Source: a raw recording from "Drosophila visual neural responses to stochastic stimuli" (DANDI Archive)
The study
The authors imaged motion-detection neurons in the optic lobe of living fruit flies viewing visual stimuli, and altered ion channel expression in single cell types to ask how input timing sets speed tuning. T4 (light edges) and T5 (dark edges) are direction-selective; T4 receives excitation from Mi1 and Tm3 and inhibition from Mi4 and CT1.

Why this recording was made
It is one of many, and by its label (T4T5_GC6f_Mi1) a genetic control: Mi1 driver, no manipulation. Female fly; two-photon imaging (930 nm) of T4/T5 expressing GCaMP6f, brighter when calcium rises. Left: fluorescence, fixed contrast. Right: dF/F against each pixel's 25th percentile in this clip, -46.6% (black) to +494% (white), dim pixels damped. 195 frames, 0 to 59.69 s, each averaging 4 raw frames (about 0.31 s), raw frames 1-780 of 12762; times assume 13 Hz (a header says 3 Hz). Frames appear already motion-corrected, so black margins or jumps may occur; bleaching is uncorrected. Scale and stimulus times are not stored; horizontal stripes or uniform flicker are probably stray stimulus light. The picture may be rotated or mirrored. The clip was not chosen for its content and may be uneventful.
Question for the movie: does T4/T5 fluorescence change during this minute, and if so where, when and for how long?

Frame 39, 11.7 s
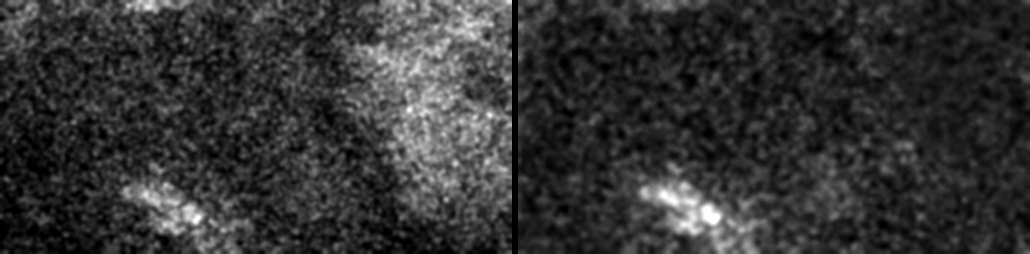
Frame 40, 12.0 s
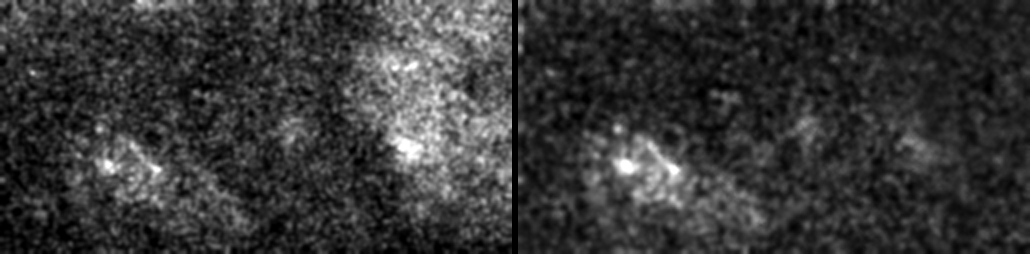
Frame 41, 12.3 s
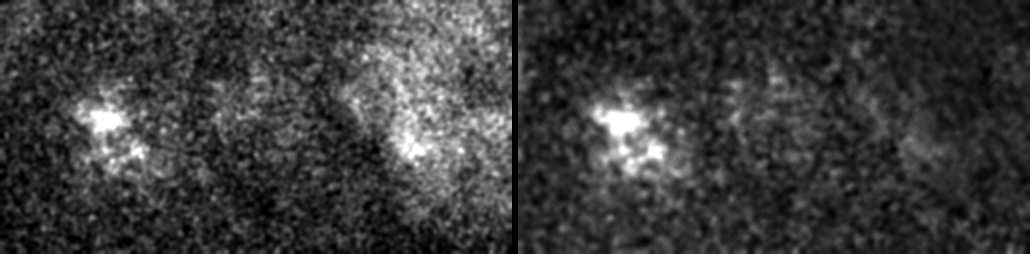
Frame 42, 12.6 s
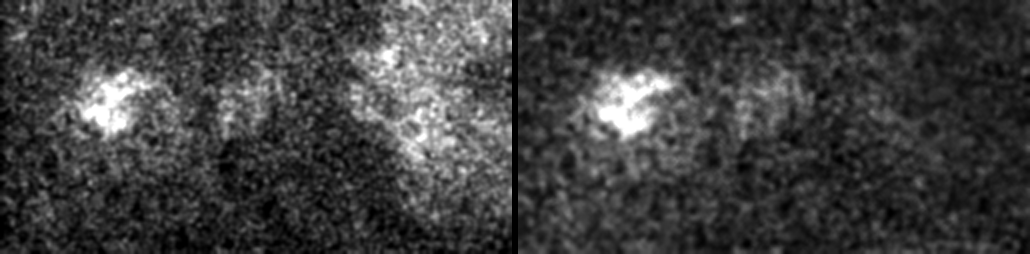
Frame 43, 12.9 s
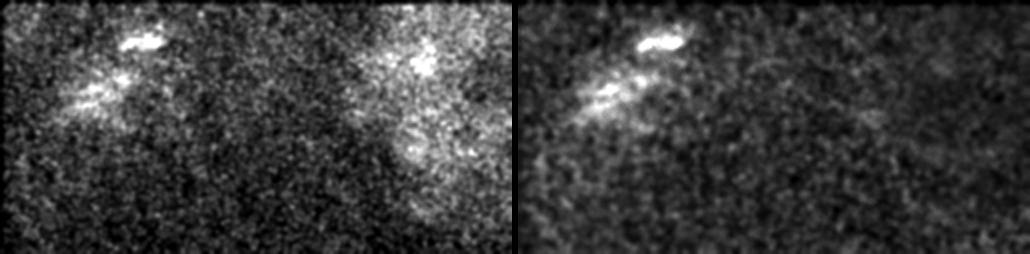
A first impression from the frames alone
The opposite-direction band is weakly active just before the strong sweep in the neighbouring band, and this recurs about 48 s later. Seen: at 10.2 s, and again at 57.8-58.2 s, a diffuse patch lies about where the 33.8 s mesh appears, so in the band used by sweeps away from the upper margin. A second patch glows nearer the neuropil. Each time, the next strong response starts in the other band at the opposite margin (11.4 and 59.4 s). The notes call this a prelude but do not place it in the opposite-direction band. Inference: T4/T5 of the non-preferred layer may respond weakly to stimulus onset, to a null-direction edge, or to an earlier edge elsewhere on the screen. Spillover from the later sweep is unlikely because the prelude leads it by more than 1 s.

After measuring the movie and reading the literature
Weak early response in the opposite-direction band
In three of three control flies of one genotype, including this one, a weak and patchy response of fly motion-sensing neurons appears more often in one direction band one to three seconds before the neighbouring opposite-direction band responds strongly, but what in the visual display or the brain causes it is untested.

What could not be tested comes first: there is no stimulus log and only one minute, and the source paper could not be opened. The cause is therefore unknown.

The observation holds. Band A is swept bottom to top at 11.4-13.5 s and band B top to bottom at 32.6-35.1 s. Before A's sweeps, on 2 of 2 occasions, a patch inside B brightens: 11 SD at 9.85 s and 12 SD at 58.15 s, while A at the same heights stays below 2 SD. It reaches about a quarter of B's own sweep. Drift is at most 0.2 px in these frames. A second patch nearer the neuropil and the upper-left corner respond too, so the prelude is not confined to B: B 10/51 and 12/51 blocks, A 3/57 and 3/57, neither 15/152 and 9/152.

It repeats in 2 of 5 other movies, both Mi1 controls, making 3 of 3 flies of that genotype. The excess is in B in 6 of 6 preludes, but nominally significant in 3 of 6. It is not seen in the other three movies, whose fields differ; no genotype conclusion follows.

The reader proposed stimulus onset, a null-direction edge or an earlier edge elsewhere. The null edge is unlikely as cause: the A edge passes at 12.6 s, with its own small B signal. Between the others I cannot decide. Onset timing is shared (8 s in 5 of 6 movies, 32 s in 6 of 6, 56 s in 5 of 6). B is nearly silent in the inferred dark-edge slot (2/51, 0/27, 0/33 blocks). A bias to B suggests weak B-direction image motion, for example a reflection of a far-side light edge on a dark screen. But the travel this needs is not shown: order along the B sweep passes a spatial-shift null in 2 of 6 preludes, mirror order in none, the first prelude has no order within B's bins, and no mirror response appears in A after light B edges. A light-onset response remains a serious rival, though control T4/T5 are reported to hardly respond to flashes (PMC13211874).

Averaging of 4 raw frames blurs order but would not create a layer bias or a repeat 48 s apart. I found no printed report in the papers opened; the source Methods may explain it. I rate B-direction motion at 0.45, onset 0.25, a new neural pathway 0.05. The full recording aligned to its stimulus log would decide. Interest is low.

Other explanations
1. Light-onset response (0.25). For: the corner responds within about 0.3 s of the epoch; occurs in the inferred light epochs only; travel is not established; rec_15982512 responds at once at 8, 32 and 56 s. Against: B exceeds A; control T4/T5 are reported to hardly respond to full-field flashes.
2. An earlier edge elsewhere, or other direction layers (0.18). For: many responding blocks lie in neither band (15/152 and 9/152). Not excluded.
3. Null-direction response as the edge crosses the same field (0.05). Against: the A edge passes these heights at 12.6 s, when a separate B signal of 35-39 raw units appears in A's order; that later signal may be null response or leakage.
4. Far-surround or contralateral neural signal (0.05). Untested.
5. Drift, noise, spillover, processing (0.02). See drift and SD above; A starts after the prelude ends.

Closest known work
Nearest: PMC13211874 (opened): GCaMP6f in T4/T5 axon terminals; controls hardly respond to full-field ON or OFF flashes, and blocking C2 or C3 reveals ON responses in all four layers. Same: T4 responses outside the preferred edge. What is left as new: a weak early-epoch response in unmanipulated flies, commoner in the opposite-direction band, in 3 flies.
PMC5582866 (opened): subtypes, layers, null-direction suppression; no prelude in passages read.
PMC5047565 (opened): direction-specific sublayers under gratings; no prelude in passages read.
PMC7069908 (opened): review; no prelude in passages read.
Others were seen as abstracts only.

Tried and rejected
Rejected: drift; spillover from A (timing and silent A); local null crossing as cause.
Withdrawn from the first draft: 'artefact' as novelty and travel as shown, because the spatial-shift null supports order in only 2 of 6 preludes. Block p values in a check ignore neighbouring-block dependence.
Other results against: rec_15982434 order rho -0.93 on 7 coarse blocks; no mirror response in A; rec_15982511 B responds at 32-32.8 s at once in 19/33 blocks, as an onset response would, though this is also the start of its preferred sweep; rec_15982434 has A 5/30 in the first prelude.
Processing check: each frame averages 4 raw frames (0.31 s), which can blur order inside a prelude lasting 3-5 frames but cannot create a layer-specific 1-2 s response. ROIs used the left fluorescence panel, not the dF/F panel or its 25th-percentile baseline; 8-bit display and 1 px smoothing would not make it recur 48 s apart. The excerpt is one minute and starts mid-schedule, so only 2 cycles are seen. The assumed 13 Hz affects all times in seconds. One plane only. Positive control: the velocity scan recovers the strong sweeps of A and B with the right sign.

